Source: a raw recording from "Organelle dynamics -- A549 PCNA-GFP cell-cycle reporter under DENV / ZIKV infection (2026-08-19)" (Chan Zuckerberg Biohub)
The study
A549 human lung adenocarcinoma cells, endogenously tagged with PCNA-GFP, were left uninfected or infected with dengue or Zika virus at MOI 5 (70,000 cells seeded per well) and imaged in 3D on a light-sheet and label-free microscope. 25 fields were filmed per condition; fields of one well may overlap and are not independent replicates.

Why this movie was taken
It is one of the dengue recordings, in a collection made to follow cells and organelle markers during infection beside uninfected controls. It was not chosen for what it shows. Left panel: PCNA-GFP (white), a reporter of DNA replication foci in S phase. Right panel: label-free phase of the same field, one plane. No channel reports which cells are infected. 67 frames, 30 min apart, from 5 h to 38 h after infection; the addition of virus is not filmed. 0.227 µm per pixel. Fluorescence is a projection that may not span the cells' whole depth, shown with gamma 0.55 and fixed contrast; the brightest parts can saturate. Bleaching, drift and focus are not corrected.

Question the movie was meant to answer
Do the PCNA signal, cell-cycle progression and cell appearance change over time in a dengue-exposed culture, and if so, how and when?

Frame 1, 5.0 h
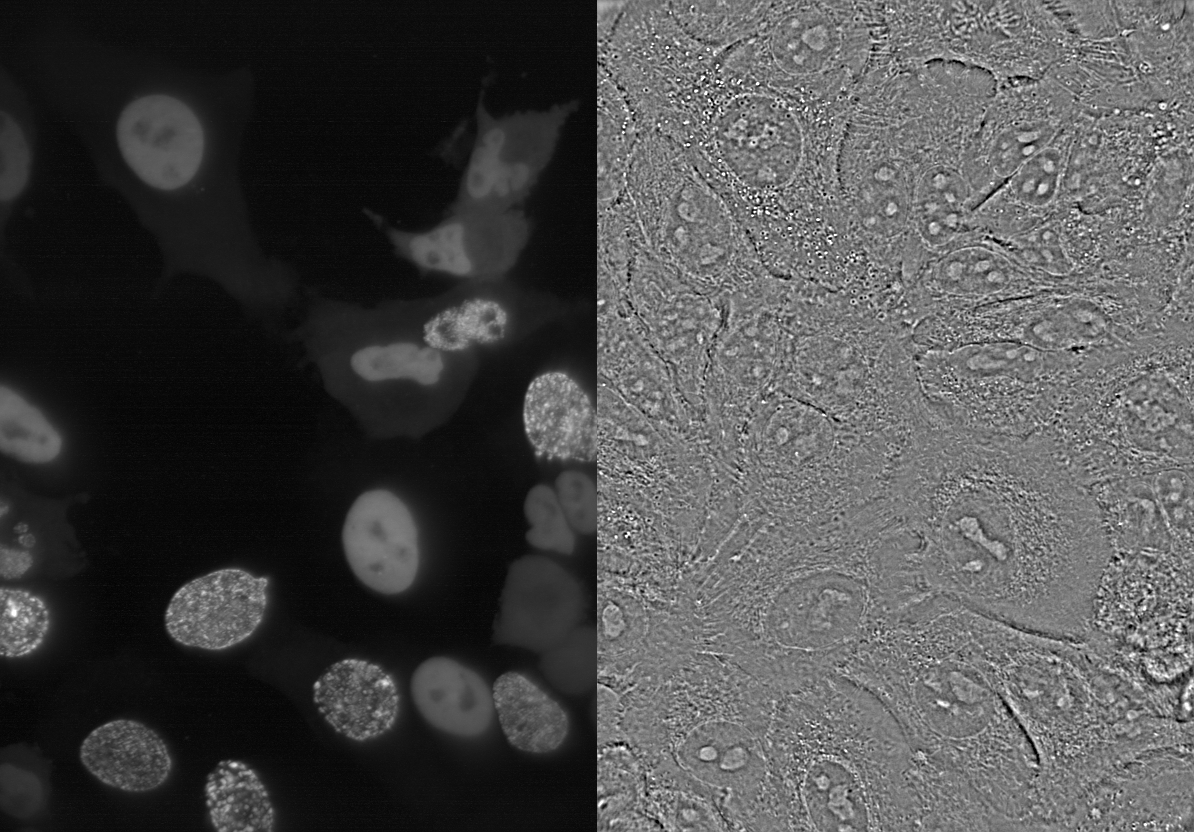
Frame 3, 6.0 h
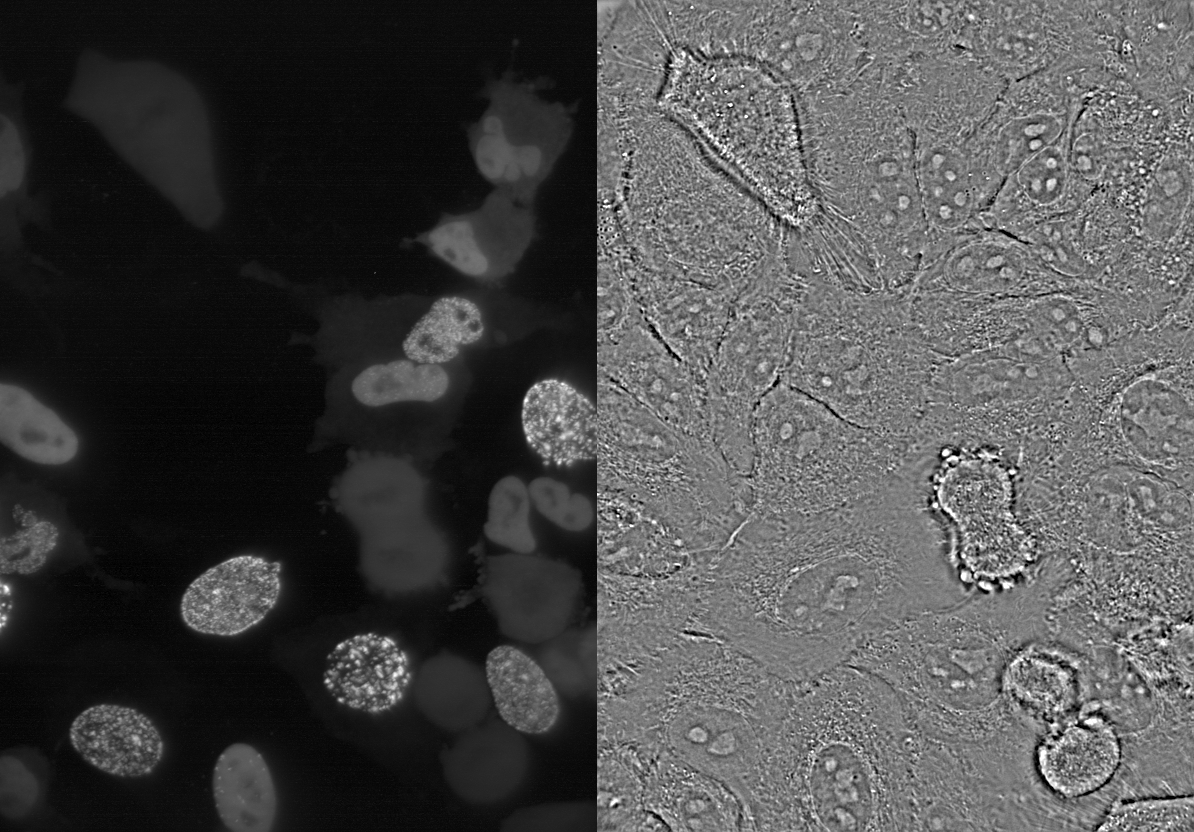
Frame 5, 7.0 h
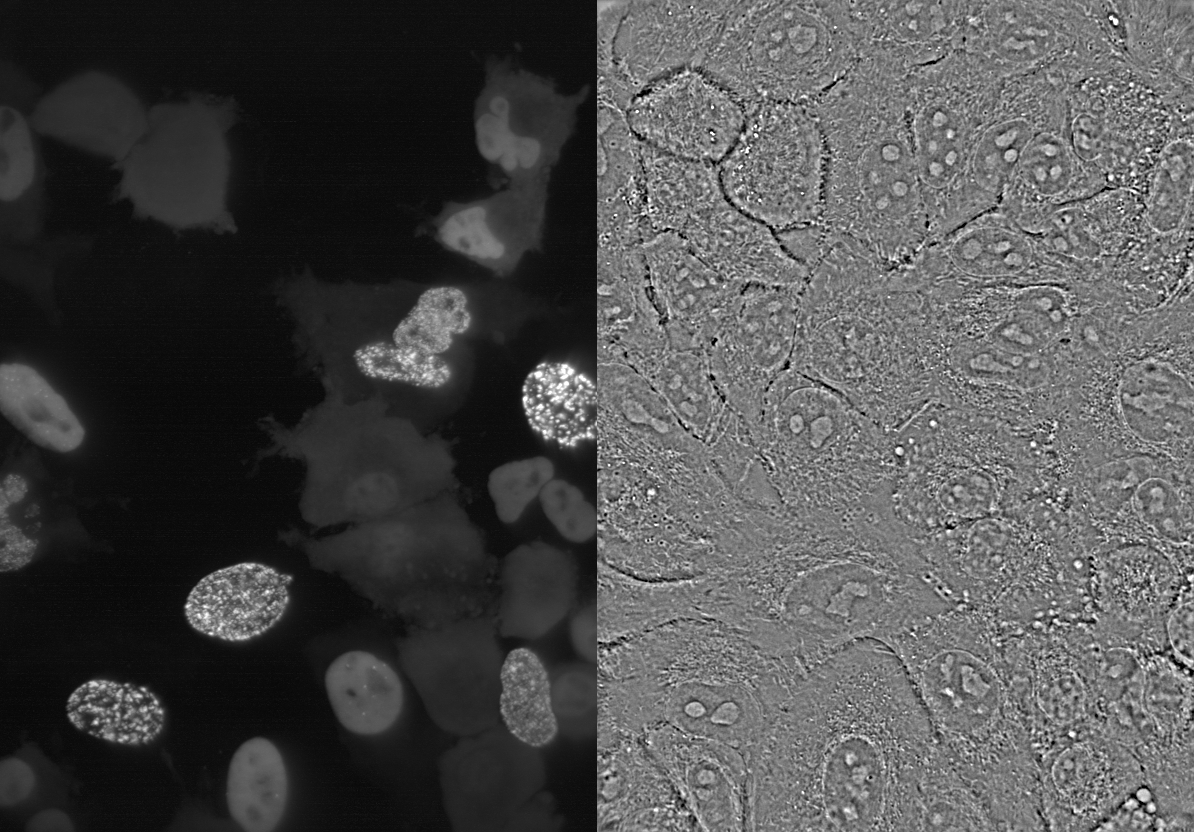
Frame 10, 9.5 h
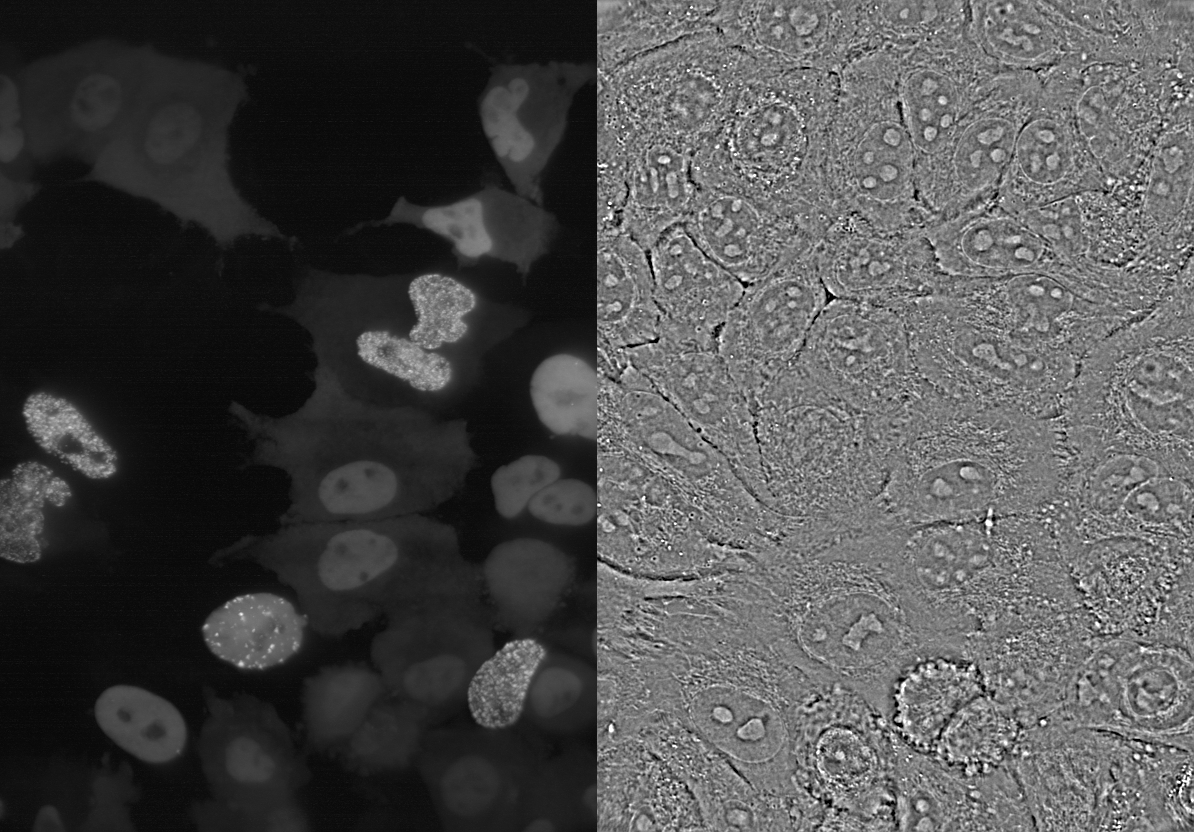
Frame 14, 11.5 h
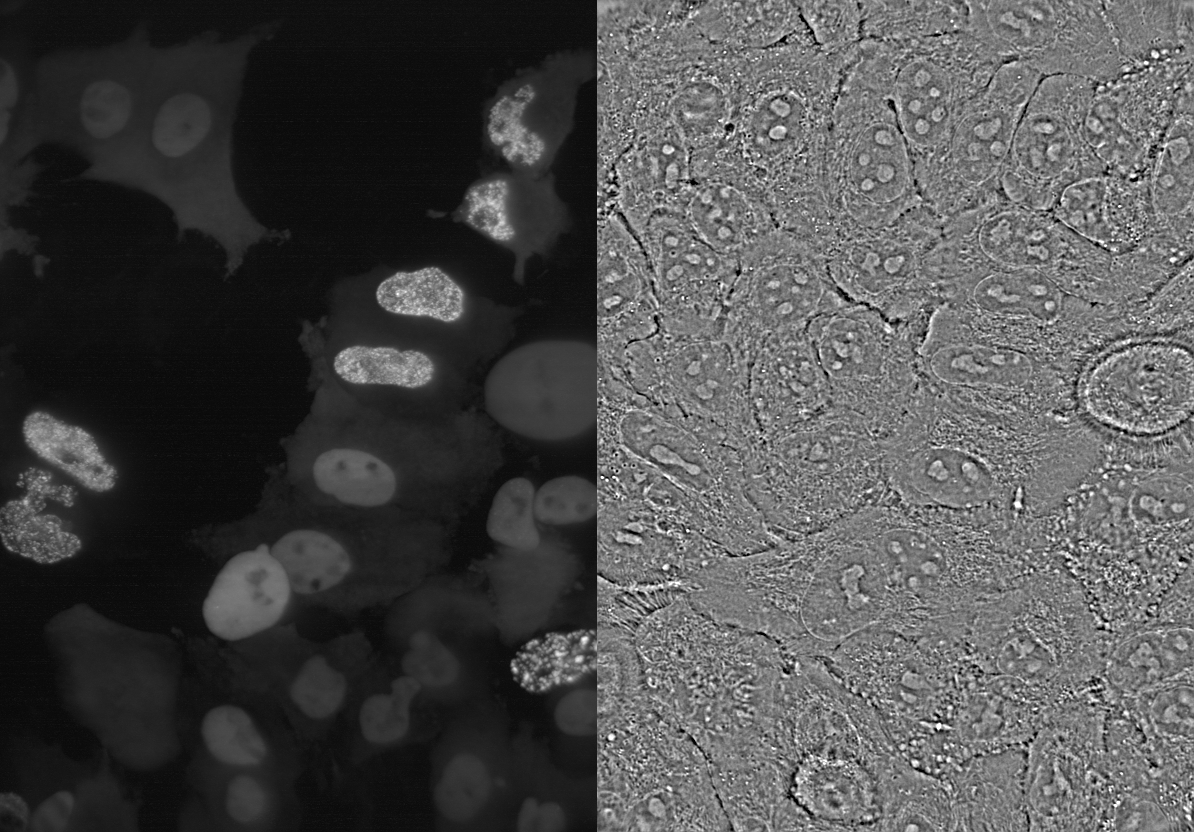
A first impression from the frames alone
Nuclei already replicating when filming began finish and divide; nuclei that begin S phase later mostly fade, stall or die. The tracked nuclei that already had foci at 5 h and stayed in view (round, oval, lower right, right border, lobed central) lost their foci and then divided. Of about ten that loaded PCNA during filming, only one clearly divided, at 28-28.5 h after about 16 h of S phase. Two that started at about 6.5-7.5 h died around the end of S phase. One that started at 14 h kept residual points and died at 36 h. One that started at 18.5 h died with foci still present. The right-border pair (12 h) and the upper central daughter (21.5 h) faded to faint grain. One upper-right nucleus finished after about 21 h, then vacuolated without mitosis. The 23.5 h entrant had not divided by 38 h. S-phase entry itself was not blocked; completion and what followed failed. Inference: cells committed before a harmful condition built up may escape it, whether that condition is infection, light dose or crowding. Late entrants had less follow-up, and one long uninfected S phase is known, so the comparison is biased and small.

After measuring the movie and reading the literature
Dengue-exposed cells may abandon DNA copying midway
In one dengue-exposed film, cells already copying their DNA at the start finished and divided, but 7 of 10 that began later never showed the normal last stage of copying, and three of these lost their replication spots yet stayed intact, which was not seen among 15 followed nuclei in uninfected films.

The decisive tests could not be run: no marker shows infection, each condition is one well, and density was not matched. One test came out against the first reader's idea. In two other dengue fields, several cells that began S phase late finished it normally, so entry time alone does not set fate.

A cell copying its DNA gathers PCNA into foci. These turn from clumped to fine grain, then, near the end of S phase, into large bright spots that vanish before division. Of 15 uninfected nuclei that entered S on film and that I could follow to an outcome, 14 did this and one died as its foci cleared.

In the dengue movie, all seven followed nuclei already replicating at 5 h completed the sequence and entered mitosis. Of ten interior nuclei that entered later, seven never showed the late bright stage. Three of these lost their foci but stayed intact: a pair entering at 12 h and one at 21.5 h. Three thinned or stayed fine-grained and died. One, entering at 23.5 h, was unresolved and perhaps still in S. Of the remaining three, one divided, one finished S without dividing and one died with residual points. The first reader's description stands. The missing late stage adds evidence that unequal follow-up does not create.

Texture peaked at 0.17-0.23 before the clean fades and at 0.26-0.60 before the 15 detected control losses. The gap is narrow and some tracks jumped. In field 0008, three nuclei lost foci at about 17, 18 and 22 h and stayed intact while a neighbour reached coarse foci. That argues against focus, bleaching or the partial-depth projection, though the raw volume was not available. Two results weaken a simple story: nuclear PCNA signal also fell in faders, and one faded nucleus later regained fine foci.

My best explanation is that something in the dengue-exposed well interrupts S phase in some cells from about 15 h. Whether it is infection, interferon, toxic medium or crowding is untested; dengue fields held 43-46 segmented objects per frame against 22-29. Early cell death could account for the three thinning cells that died. Repression of host translation by dengue (PMC5225315, not opened) is one possible route.

No paper accompanies the record. Seven searches found no report of dengue aborting S phase in single cells, but I opened no literature paper. Needed next: blinded scoring of all 75 fields, replicate and density-matched wells, viral staining, and EdU in faded nuclei.

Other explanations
1. Unequal follow-up: about 10% as the whole answer. It explains missing mitoses and the 23.5 h entrant, but not the three clean fades or the deaths.
2. Light or time on stage alone: about 10%. Controls on the same schedule reached the late stage in 14 of 15. Equal dose is assumed; the record gives none.
3. Crowding or another well difference: about 25%. Segmented objects per frame were 43-46 in dengue fields against 22-29 in controls, and each condition is one well. Against it: neighbours in one field differed, and crowding usually blocks entry to S (established knowledge). Not excluded.
4. Early cell death rather than a replication-specific fault: about 35%, overlapping with the main explanation. Fits 3 of the 7 main cases, which died, and the one control exception; fits the three clean fades poorly.
5. Abnormal or shared-cytoplasm A549 cells: about 10%. Some failing nuclei sit in such cells, but lobed control nuclei reached the late stage.
6. Loss of PCNA-GFP level rather than release from DNA: about 20%, overlapping. Mean signal fell in faders; integrated signal was not measured.
7. Projection, focus, bleaching or tracking: about 5-8%. The projection may omit part of a nucleus's depth, so a nucleus moving in depth could look smoother. Against it: outlines and nucleoli stayed visible, the smooth state lasted hours and neighbours stayed sharp. The raw volume was not available. Track swaps were found and corrected by eye.

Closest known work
I opened no literature paper, only the dataset record; everything below rests on titles and abstract openings, so the novelty judgement is weak.
- PMC5225315 (not opened), the nearest: dengue and Zika strongly repress host translation in human cells. Same viruses and a possible route; no PCNA or S-phase result in the text shown.
- PMC9093132 (not opened): Zika triggers unscheduled mitosis with DNA damage in neural progenitors. Related virus; different cell type and phase.
- PMC9606669 (not opened): Zika induces DNA breaks in neural progenitors; no S-phase timing in the text shown.
- PMC9235186 (not opened): duck hepatitis A virus raises the S-phase fraction by flow cytometry. A virus that holds cells in S; different virus, not single-cell.
- PMC5464964 (not opened): endogenous PCNA as a live cell-cycle reporter; no infection in the text shown.
- PMC11124252 (not opened): laser light causes PCNA accumulation in S-phase nuclei; accumulation, not loss.
Left as possibly new: single-cell loss of PCNA foci before the late-S stage, with the nucleus surviving, in a dengue-exposed culture.

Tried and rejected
- Fully automatic fate calling: rejected; tracks break or swap nuclei. Fates come from strips and crops, with texture as support.
- 'Late entrants all fail': rejected; 2 of 10 in the main movie and several in fields 0008 and 0085 completed S.
- 'PCNA simply disperses at constant level': dropped; mean nuclear signal fell in faders.
- 'Loss is permanent': dropped; one nucleus in field 0008 regained fine foci.
- Focus or bleaching as sole cause: unlikely, as neighbours stayed sharp.
- Possible control counterexample (field 0039, lobed nuclei, loss at 31 h): the cell rounded and fragmented within about 1 h, so death, not a clean fade.
- All 40 calls were used before this revision, so no further test could be run; Zika and dengue fields 0119 and 0078 were not examined.

